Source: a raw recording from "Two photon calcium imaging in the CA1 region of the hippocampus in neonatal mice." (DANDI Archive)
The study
The authors image hippocampal CA1 by two-photon microscopy in unanaesthetised, head-fixed mouse pups aged 5 to 12 days, usually recording spontaneous movements too, to ask how pyramidal cell and interneuron activity relates to the pup's movements and whether this changes with age.

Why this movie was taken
It is one of many recordings in that collection, not chosen for what it shows, and may be uneventful. Wild-type pup, postnatal day 7, spontaneous activity, CA1 pyramidal cell layer. GCaMP6s (virus injected into the ventricle at P0) is expressed in pyramidal cells and interneurons, which no marker separates here; brightening reports calcium rises. One grey panel, one optical plane, 1 µm per pixel (nominal), about 314 x 288 µm. Excerpt of 0-59.75 s, 216 frames about 0.28 s apart, each averaging 3 raw frames (about 10.8 Hz), so brief events are blurred. Motion-corrected by the authors, edges trimmed, lightly smoothed, fixed contrast, gamma 0.8; bleaching not corrected. No stimulus. Recorded movements: long, 23.9-29.3, 31.4-35.0, 36.4-39.3, 40.2-42.8, 49.8-57.0 s; twitches, 7.9, 10.0, 18.3, 47.0 s; unclassified, 43.8 s. Movements can shift the focal plane, changing brightness without calcium change.

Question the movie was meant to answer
Which cells, if any, change in calcium signal, when, and is there any relation to the recorded movements?

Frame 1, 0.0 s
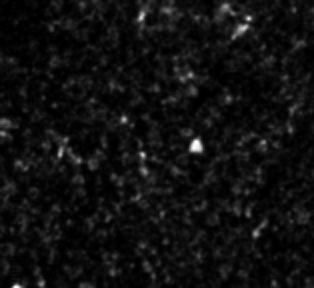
This is CA1 in a seven-day-old mouse, where the densely packed pyramidal somata and scattered GABAergic interneurons are still wiring into a circuit. When a neuron fires, voltage-gated channels, and NMDA receptors during synaptic drive, let calcium in; GCaMP6s binds it and brightens, then fades over a second or more as calcium is cleared, so bursts register better than single spikes. In other work on pups of this age, twitches and longer movements send sensory feedback to the hippocampus that recruits CA1 neurons, alongside internally generated synchronous events. GABA's effect is also changing around this age, from largely excitatory toward inhibitory. The recording asks which cells fire spontaneously, and whether they do so around movements.

At the start, the first recorded twitch is still almost eight seconds away. Most of the layer looks to be at low calcium: somata are barely above background, a few as faint rings, as expected when GCaMP is kept out of the nucleus. One compact, roughly 13 µm soma is far brighter, and a few elongated profiles are moderately bright. These could be active neurons, or cells with high expression or raised resting calcium; a single frame cannot separate these, nor identify interneurons.

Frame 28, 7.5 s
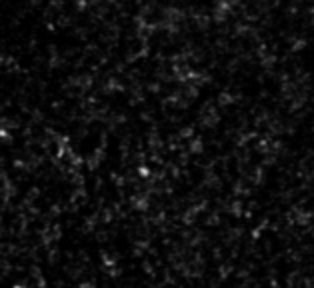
A synchronous event recruits part of the CA1 population without any recorded movement. Between 3.9 and 5.0 s, a scattered set of somata, several with dark nuclei, brighten together with some smaller, compact profiles that could be processes or edges of cells. Most have dimmed by 6.1 s and are near background by 7.5 s. Neighbouring structures keep their place and shape, and this gradual fade fits calcium clearance better than a focal shift. The first listed twitch comes only at 7.9 s, so the event is probably internally generated, although an undetected movement remains possible.

Individual cells also fire separately. The brightest soma fades steadily over the whole interval, so its initial brightness was mostly the tail of an earlier calcium rise, probably a strong burst, rather than just high expression. An elongated profile near the edge also fades by 3.9 s, when one ring-shaped soma lights up alone. At 7.5 s a different compact profile is bright, before the twitch.

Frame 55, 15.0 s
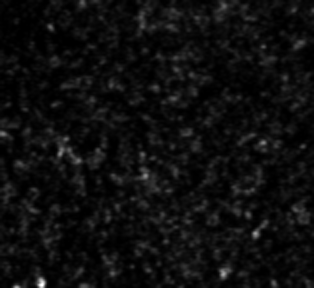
A second synchronous event recruits cells across the layer, this time just after a twitch. At 8.1 s the twitch recorded at 7.9 s blurs the plane for a frame; from 8.3 s scattered somata and compact profiles brighten together, including a ring-shaped soma with a dark nucleus, and most reach half their rise by 8.9 s. They are dimmer at 10.0 s and mostly near background by 11.1 s, in stable positions, so calcium entry and clearance explain this better than a focal shift. A lag of roughly half a second fits sensory feedback: in neonatal rats, somatosensory stimulation evokes hippocampal sharp waves after about 0.2 s (PMC10217913). However, one cell had already brightened by 7.8 s, too close to the twitch to order, and the earlier event without recorded movement means one pairing could be coincidence.

The 10.0 s twitch brings no comparable population response. One new profile is already rising at 9.7-10.0 s, so its calcium entry probably began before it; refractoriness after the first event is possible but untested.

Activity then becomes individual. One compact soma near the edge brightens strongly by 12.5 s, stays bright at 13.9 s and fades by 15.0 s, without recorded movement. Another profile, also near the edge, stays bright from 8.9 s onward, suggesting repeated firing or slow clearance.

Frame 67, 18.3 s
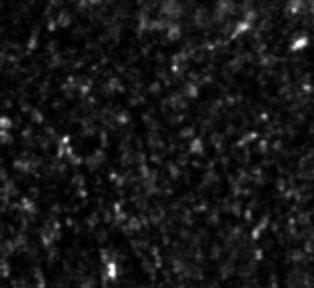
The third population event is beginning right at the 18.3 s twitch, after a quiet spell and a small early group of active cells. Until 16.7 s most of the layer stays at low calcium, apart from one compact profile that brightens from 15.6 s, peaks around 16.7-17.2 s and then fades. By 17.2 s a roughly triangular soma and a tapering cell have brightened, the latter with a bright spot along the line of its process, suggesting that calcium rose in a neurite too. Between 17.8 and 18.3 s many more somata and compact profiles brighten across the field, two of them strongly.

The early cells fired about a second before the twitch, so its feedback cannot have started them. Spontaneous network drive, perhaps shared with the motor output, is one possibility. The broad rise is too close to the twitch to order, and GCaMP6s rises slowly. Branched and elongated profiles keep their places, but some brightening in this single frame could be a focal shift; gradual decay afterward would support calcium.

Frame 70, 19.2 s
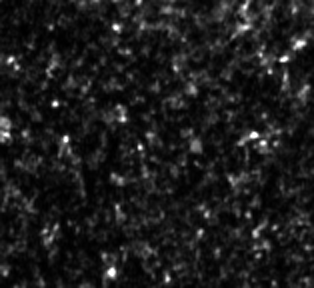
The population event keeps recruiting cells after the 18.3 s twitch instead of decaying, so calcium is now rising in a later group. From 18.9 s, new compact profiles brighten across the layer, and one beside the bright soma at the edge strengthens further by 19.2 s, as does the end of an elongated cell. Many of these are smaller than somata, and thin processes are visible near some, so they may be neurites or the edges of cells. The triangular soma, active before the twitch, stays lit without strengthening.

This later recruitment has the right timing for sensory feedback from the twitch, added to activity already under way, although a continuing spontaneous burst would look similar. Focus probably also shifted: at 18.6 s the tapering cell briefly dims and blurs while a forked process appears elsewhere, and both changes largely reverse by 18.9 s. The progressive brightening to 19.2 s in stable positions is better evidence of calcium than that brief change.

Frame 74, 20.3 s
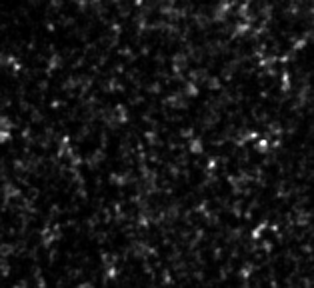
The population event is now subsiding, as most recruited cells stop firing and clear their calcium. Many compact profiles that were bright at 19.2 s dim progressively to 20.3 s, including those along the layer's edge and the bright end of the tapering cell, while their positions hold. This gradual, in-place decay is what calcium clearance predicts, and strengthens the case that much of the brightening around the 18.3 s twitch was calcium rather than focal shift.

A few cells run on a different schedule. The compact profile beside the tapering cell stays bright as its neighbour fades, and an elongated profile brightens by 19.5 s and persists. An isolated profile first appears at 19.7 s and strengthens through 20.0 s, when most of the layer is already declining. It starts more than a second after the twitch, so late network recruitment or independent firing seems likelier than prompt sensory feedback. No movement is recorded in this interval.

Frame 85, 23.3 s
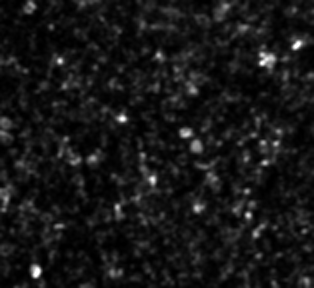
Two further population events recruit the layer before any new movement is recorded, so CA1 can synchronise here without a recorded movement to trigger it. The first, smaller one interrupts calcium clearance: between 20.8 and 21.4 s about 25 scattered profiles brighten together and hold their shape, including a soma lit as a crescent, probably around a dark nucleus, and an isolated compact profile. Most are fading by 22.0-22.2 s. This is about 2.5 s after the 18.3 s twitch, late for prompt sensory feedback, so a rebound of the network after the previous event, or fresh internal drive, is likelier.

The next event starts at 22.8 s, about a second before the long movement recorded at 23.9 s, so feedback from that movement cannot have triggered it. A few scattered cells lead, including one of two neighbouring central somata. By 23.3 s many more have joined, among them a clustered profile and an elongated one that were dim at 22.8 s, and the isolated compact profile fires again.

This repeats the early-group-then-many order seen at 18.3 s, and fits internal drive, possibly shared with the motor output, though movement below the detection threshold could also contribute. Older profiles stay in place, but a thin curved one newly visible at 23.3 s could reflect a slight focal shift.

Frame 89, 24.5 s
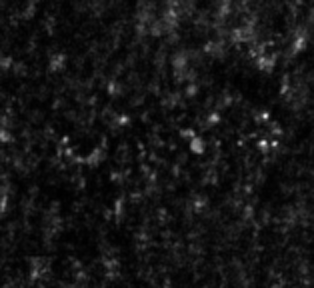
The pup's long movement starts at 23.9 s and displaces the tissue, so calcium can no longer be followed reliably in many cells. Before that, the population event that began at 22.8 s had stopped spreading: the same cells are lit at 23.3 and 23.6 s, with no clear new recruits. Several dim by 23.9 s, which could be early calcium clearance or the first displacement.

By 24.2 s the bright isolated soma is lost within one frame, much faster than GCaMP6s normally decays, while the tissue around it smears. The clustered profile loses its shape, and one of the two neighbouring central somata flattens while the other looks broader. These changes suggest that the plane now cuts the cells at different levels, so the dimming does not show that they fell silent.

A compact profile above the central pair appears at 24.2 s and persists, and a small one among the puncta strengthens by 24.5 s. Both could be neurons recruited by movement feedback, but structures entering focus are at least as likely.

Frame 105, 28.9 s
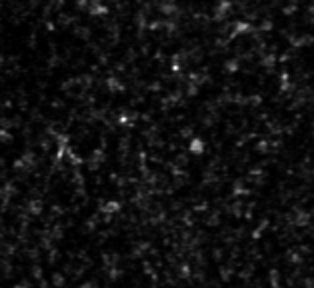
A few cells carry calcium signals during the long movement, without a new population-wide event. Near the edge, an elongated cell with short branches brightens strongly between 24.5 and 25.3 s, probably a soma with its proximal processes. Its processes fade first, and its thicker part dims gradually until little remains at 28.9 s. The brightest punctum in the nearby cluster also peaks around 25.3 s and declines in place over about three seconds. These slow decays fit calcium clearance after a burst, so the punctum's earlier strengthening now looks more like calcium than refocusing. Both rises follow movement onset, as sensory feedback would predict, yet they fade while movement continues, so firing was not sustained throughout it.

A compact soma beside the elongated cell is distinct by 26.7 s, then fades. The central soma and an isolated compact profile stay visible, suggesting repeated firing or high baseline fluorescence. The forked process emerging around the dark region, and the triangular cell and new bright spot at 28.9 s, could partly reflect changing focus.

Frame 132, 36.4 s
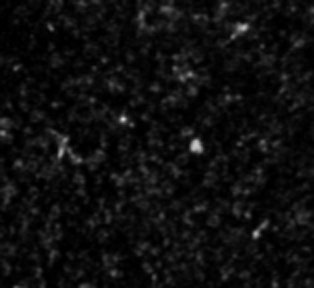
No population-wide event is recognisable, and the layer mostly stays at low calcium while a few cells carry the activity. Just before the first long movement ends at 29.3 s, a small crescent below the central soma lights up, brightest at 29.2 s. It fades in place over the next two seconds, probably one cell clearing calcium during the pause. The isolated compact profile and the central soma dim slowly over the same pause.

The second long movement, from 31.4 s, disturbs the plane. The forked process sharpens, then by 32.8 s the layer is blurred and the central soma is partly ring-like, so a deeper or shallower level is probably in view. Most profiles that appear now do not keep their shape.

By 33.9 s familiar shapes return, yet the central soma and compact profile are much brighter than at 30.0 s. Calcium probably rose in both during movement, consistent with sensory feedback, although incomplete refocusing remains possible. Both then decline partly by 36.4 s, in place, as clearance predicts, the soma remaining the brighter. Another small profile brightens within a frame or two at 34.2 s, peaks at 34.5 s and fades over about two seconds, a clear single-cell transient.

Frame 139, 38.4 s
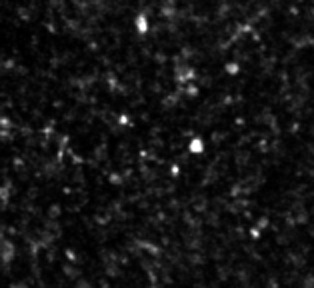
The third long movement, from 36.4 s, is accompanied by a broad but staggered rise in activity, from a nearly silent layer to dozens of bright profiles within two seconds. The two cells that probably responded to the second movement take in calcium first. The central soma brightens in place from 36.7 s and reaches the display's ceiling by about 37.5 s, so later changes in it are hidden; the isolated compact profile, which had been declining, strengthens to 38.1 s. Both keep their shape while tissue around them smears at 36.7, 37.0 and 37.8 s, so calcium explains their rise better than refocusing. Repeated timing after movement onset fits sensory feedback, although these cells have also been active at rest.

More cells then join one after another. A soma beside the punctate cluster appears by 37.8 s and strengthens, one near the edge goes from faint at 38.1 s to very bright at 38.4 s, and a small profile below the central soma lights up only then. Recruitment spread over more than a second, rather than one synchronous burst, suggests sustained or repeated drive. Focus still contributes: the triangular cell gives way to a thin branched process, and many of the new profiles change shape or vanish within a frame or two.

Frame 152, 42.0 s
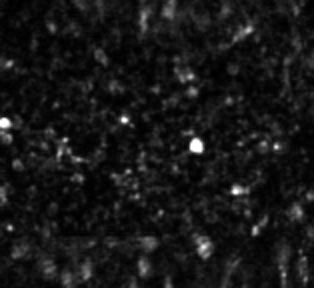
Recruitment during the third movement reaches its height at about 38.9 s, then many cells clear calcium around the pause that begins at 39.3 s. By 38.9 s one soma near the edge is very bright, with ring-shaped neighbours beside it, and a small soma on the far side of the central one from the forked process lights up and shows fine processes by 39.5 s. So many sharp cells appearing together near the edge could partly reflect refocusing. The profile below the central soma, the soma beside the cluster and the bright one near the opposite edge fade in place by 40.0 s, as clearance predicts, so calcium contributed to the rise.

After the fourth movement starts at 40.2 s, bright profiles multiply again, though most do not hold their shape. One cell brightens by 40.9 s and shows short processes at 41.4 s; sensory feedback could explain its calcium rise, though its changing outline suggests shifting focus too. The central soma stays at the display's ceiling across both movements and the pause, so its high calcium outlasts movement but any modulation by movement is hidden. Near the lower edge, cells lost or newly visible by 42.0 s amid displaced tissue cannot be scored.

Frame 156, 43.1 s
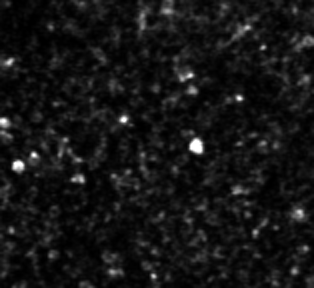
Three neighbouring cells near the forked process take in calcium late in the fourth movement, while no synchronous event can be recognised in the rest of the layer. A round soma, already faintly visible at 42.0 s, brightens sharply by 42.2 s, is strongest around 42.5-42.8 s and is only slightly dimmer at 43.1 s. The adjacent cell follows, with a bright cap on a dimmer round body emerging at 42.5 s and persisting. A soma just below the forked process rises more weakly, from 42.0 s to 43.1 s. All keep their positions beside a stable forked process, so firing explains this better than refocusing. They rise about two seconds after movement onset, so delayed sensory feedback or local network drive could recruit them; their sequence alone does not show a connection.

Elsewhere, a cell with a short process dims over the second, as calcium clearance predicts, and the central soma stays bright after movement ends at 42.8 s. A compact profile brightens only at 43.1 s. Toward the lower edge, cells vanish or smear as tissue shifts, so their activity remains unreadable.

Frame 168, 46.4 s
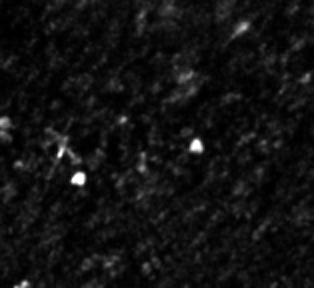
A single soma below the forked process takes in calcium strongly after the unclassified movement at 43.8 s, while the population as a whole stays quiet. It was already moderately active before that movement and is briefly dimmed at 44.2 s, when the plane is disturbed. It then rises from 44.5 s, is very bright by 45.0-45.3 s and remains so to 46.4 s in the same place. A burst, or repeated firing, fits best. The second rise could be movement feedback, but the earlier activity and recruitment of one cell make that weak evidence.

The round soma that fired late in the fourth movement fades smoothly over about three seconds, as clearance predicts. Its capped neighbour dims slowly, then drops by nearly half within one frame at 44.5 s, which is more likely displacement. A soma near the lower edge is already bright at 43.6 s, before the recorded movement, blurs at 44.2 s and then declines from 44.7 s. The central soma stays bright throughout.

The forked process strengthens gradually, perhaps partly from calcium, but its newly visible fine branches, with streaked tissue at 46.4 s, suggest displacement before the recorded 47.0 s twitch.

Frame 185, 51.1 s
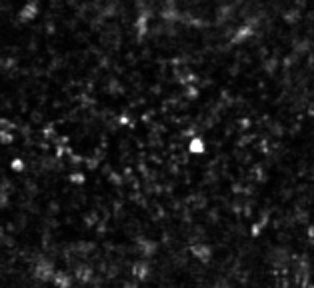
Another population event, smaller than the largest but comparable to earlier ones, follows the 47.0 s twitch. Tissue smear at 47.2 s marks the displacement, and the soma below the forked process dips with it, then recovers fully by 47.8 s. With the plane steady again, about 19 scattered profiles brighten together and hold their shape, most reaching half their rise between 47.5 and 48.4 s. They include two small profiles in the centre that peak at 48.4-48.6 s, the isolated compact profile, and an elongated cell that peaks more slowly around 49.2 s. Most fade in place by 49.5-50.0 s, so calcium entry and clearance explain this better than refocusing. A lag of about half a second or more repeats the sequence after the 7.9 s twitch and fits sensory feedback, though two pairings do not establish it.

The soma below the forked process becomes a crescent by 49.5 s, before the long movement at 49.8 s, and fades, probably as calcium clears. After movement onset, the round soma beside the forked process that fired late in the fourth movement rises again, from faint at 50.3 s to bright by 50.6-51.1 s. Movement feedback could recruit it, but the fork now breaks into puncta and cells near the lower edge are displaced, so focus may contribute. The central soma stays at the display's ceiling.

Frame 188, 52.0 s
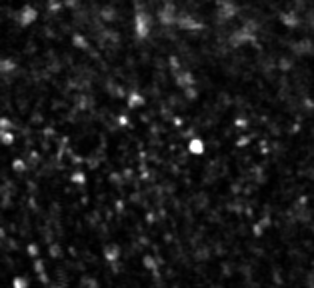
Brightening spreads widely about 1-2 s into the long movement, but the plane is now so displaced that only a few cells can be credited with calcium entry. A small profile beside the central soma, faint at 51.1 s, is bright by 51.4 s and persists to 52.0 s. Across from it, one cell strengthens at 51.4 s and a second, elongated profile joins by 51.7 s. Their staggered starts and stable positions make firing plausible, driven by movement feedback or by local spontaneous activity. The central soma cannot serve as a focus check, because it is at the display's ceiling.

Other brightening is less secure. The soma below the forked process swells from a flattened to a full round profile at 51.7 s, then flattens and dims within one frame, faster than GCaMP6s usually decays, so the plane probably cut it differently. A soma above the fork appears abruptly at 51.7 s and persists, while an outlined process surfaces nearby. Along the lower edge, cells emerge as smear clears by 52.0 s, which mainly suggests refocusing.

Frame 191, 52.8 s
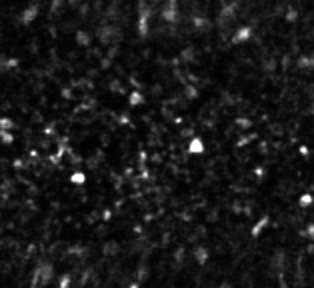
The layer is brighter than at any time since the 19 s event, but displacement is so strong that a population event can be neither confirmed nor excluded. About 80 profiles are bright at 52.5 s, against about 14 at movement onset, yet only about a fifth of the brightenings since onset keep their shape. On the far side of the central soma from the forked process, two compact somata near the edge go from faint or absent at 52.2 s to very bright at 52.8 s. Neighbouring profiles change shape meanwhile, so the somata may have moved into focus rather than fired. A smaller profile nearer the central soma strengthens stepwise over the same frames in one place, which fits GCaMP6s after a burst better; delayed movement feedback or local drive could recruit it.

The soma below the forked process is fully bright again at 52.2 s and stays bright, which confirms that its dip at 52.0 s was displacement, not calcium clearance. The fork regains a side branch, and a cell near the upper edge brightens, dims and brightens again in successive frames, both better explained by the plane moving. Cells along the lower edge smear or vanish by 52.8 s and cannot be scored.

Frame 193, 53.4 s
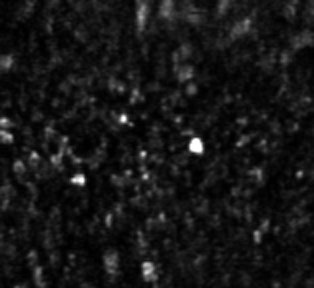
The plane begins to return while the movement continues, and cells seen only during the worst displacement disappear. The two compact somata near the edge, bright at 52.8 s, are lost by 53.1 s and stay absent at 53.4 s, when familiar structures are clearer again. GCaMP6s does not normally decay that fast, so they largely passed through focus. The smaller profile nearer the central soma dims over the same frames instead of vanishing, which suits calcium clearance, although its outline also spreads. The soma below the forked process flattens and partly splits, as expected if cells are cut at different levels.

The central soma keeps its position at the display's ceiling, consistent with sustained high calcium, though changes in it are hidden. The isolated compact profile between it and the fork recovers by 53.1-53.4 s from a dip at 52.8 s, so refocusing explains this better than new calcium entry. A lobed cell surfacing near the lower edge amid smear cannot be scored. Overall fluorescence remains well above its level at movement onset even as the plane recovers, so part of the widespread brightening was probably calcium.

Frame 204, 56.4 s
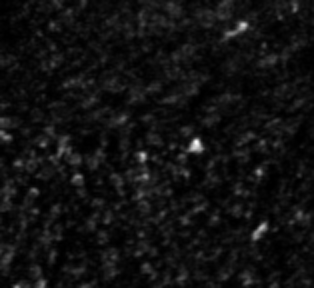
Most cells clear calcium late in the long movement, and only a few isolated ones take it in, with no population-wide event. The soma below the forked process dims steadily from 53.4 to 54.5 s and remains as a faint ring at 55.3-55.9 s. This gradual fade in place fits clearance after its sustained firing.

A soma beside the central one, absent at 53.4 s, is a ring around a dark nucleus by 53.9 s and fades over about two seconds. That fast rise and slow decay makes a calcium transient likely. Another ring-shaped soma on the opposite side appears more briefly around 55.0-55.3 s. An elongated profile toward the lower edge strengthens by 55.3 s and persists. Both begin during movement, but several seconds after onset, so feedback is only one possible drive.

The central soma narrows by 55.9 s and dims by 56.4 s, while the tissue streaks and a tapering cell near the upper edge sharpens. Displacement probably explains much of this, so falling calcium is unproven.

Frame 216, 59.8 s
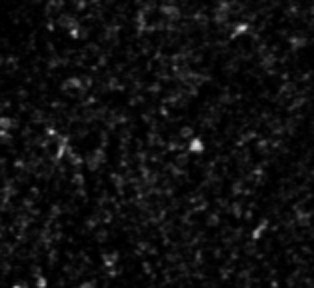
The layer returns to rest after the long movement ends at 57.0 s, with cells clearing calcium and no population event. As the plane steadies, the central soma recovers by 57.0 s, so its dimming at 56.4 s was mainly displacement. It then dims steadily to 59.8 s, losing at least a third of its signal in a stable plane, so its long calcium elevation is now genuinely clearing. A compact profile between it and the forked process, the elongated profile toward the lower edge and the soma below the fork fade in place too.

In the last two frames, without recorded movement, a compact profile near the upper edge and another beside the fork brighten abruptly, while a ring-shaped soma strengthens. Their neighbours hold position, so spontaneous firing is likely, but with no later frames neither their decay nor a wider event can be checked.

Overall, the clearest population events came before the first long movement, some without or ahead of recorded movement, with one more after the 47.0 s twitch. Long movements accompanied broad but staggered brightening, much of it obscured by displacement, which does not establish that movement caused it.

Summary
CA1 pyramidal cells and interneurons of this seven-day-old pup share a still-maturing circuit. Firing admits calcium through voltage-gated channels and, during synaptic drive, NMDA receptors; GCaMP6s reports it with a slow rise and slower decay. In other work on neonatal rodents, both internal network drive and sensory feedback from movement recruit these cells.

Here, sparse firing was punctuated by six recognisable population events: at 4.2-5.3 s, 8.3-8.9 s, about 17-19 s (the largest), 20.8-21.4 s, from 22.8 s, and 47.5-48.4 s. In the third and fifth, a few cells led and many joined within about a second. Calcium then mostly cleared in place, except that displacement cut short the view of the fifth.

Long movements looked different. Brightening was widespread in most of them, especially near 38.9 s and 51-53 s, but it was spread over two seconds or more and many profiles changed shape as the plane moved. The central soma faded to a minimum by 15 s, rose in steps from 17.0 s, reached the display's ceiling by about 37.5 s and stayed near it until about 56 s. After 57.0 s it and most other active cells dimmed, until a few brightened in the last two frames.

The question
The movie answers this partly. It clearly shows that scattered cells change in calcium signal, best where roughly 20-50 profiles per event brighten and decay in place: 4.2-6.7, 8.3-11.1, 18.3-20.3, 20.8-22.2 and 47.5-50.0 s.

The relation to movement is mixed. Two events (4.2, 20.8 s) had no recorded movement near their start, two followed twitches by about half a second (7.9, 47.0 s), one began before the 18.3 s twitch and grew after it, and one began about a second before the 23.9 s movement. The 10.0 s twitch brought no event. The central soma and a compact profile brightened during the second and third long movements (33.9, 36.7-38.4 s), but were also bright at rest, and the soma's later changes are hidden by saturation. Displacement obscures many cells during movement (24.2, 51.4-53.1 s), so population events there can be neither confirmed nor excluded. Cell type and causation remain unresolved.

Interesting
1. A few cells fired before the wider population at 17.0 and 22.8 s. They could be early-recruited or hub-like cells, which are known among early-born GABAergic neurons of the neonatal hippocampus (PMC7486410). Confidence is moderate for the order, low for any special role. Faster imaging over many events, an interneuron marker and single-cell stimulation would test it.

2. The central soma changed from low to long-lasting high calcium, spanning movements and pauses, and began to clear only at the end. It could be a tonically firing interneuron, a bursting pyramidal cell or a stressed cell clearing calcium poorly. The prolonged signal is secure; its cause is not. Targeted electrical recording with a cell-type marker, unsaturated imaging, then a later check of cell health, would separate these.

3. Recruitment was tight at rest and after twitches (most cells within about a second) but staggered during long movements. Sustained sensory input or a different network state could spread the firing, or displacement could hide true synchrony. Confidence is low from one minute. Longer volumetric imaging with a calcium-insensitive reference label and hippocampal field recording, then blocking sensory feedback from the limbs, would test this.

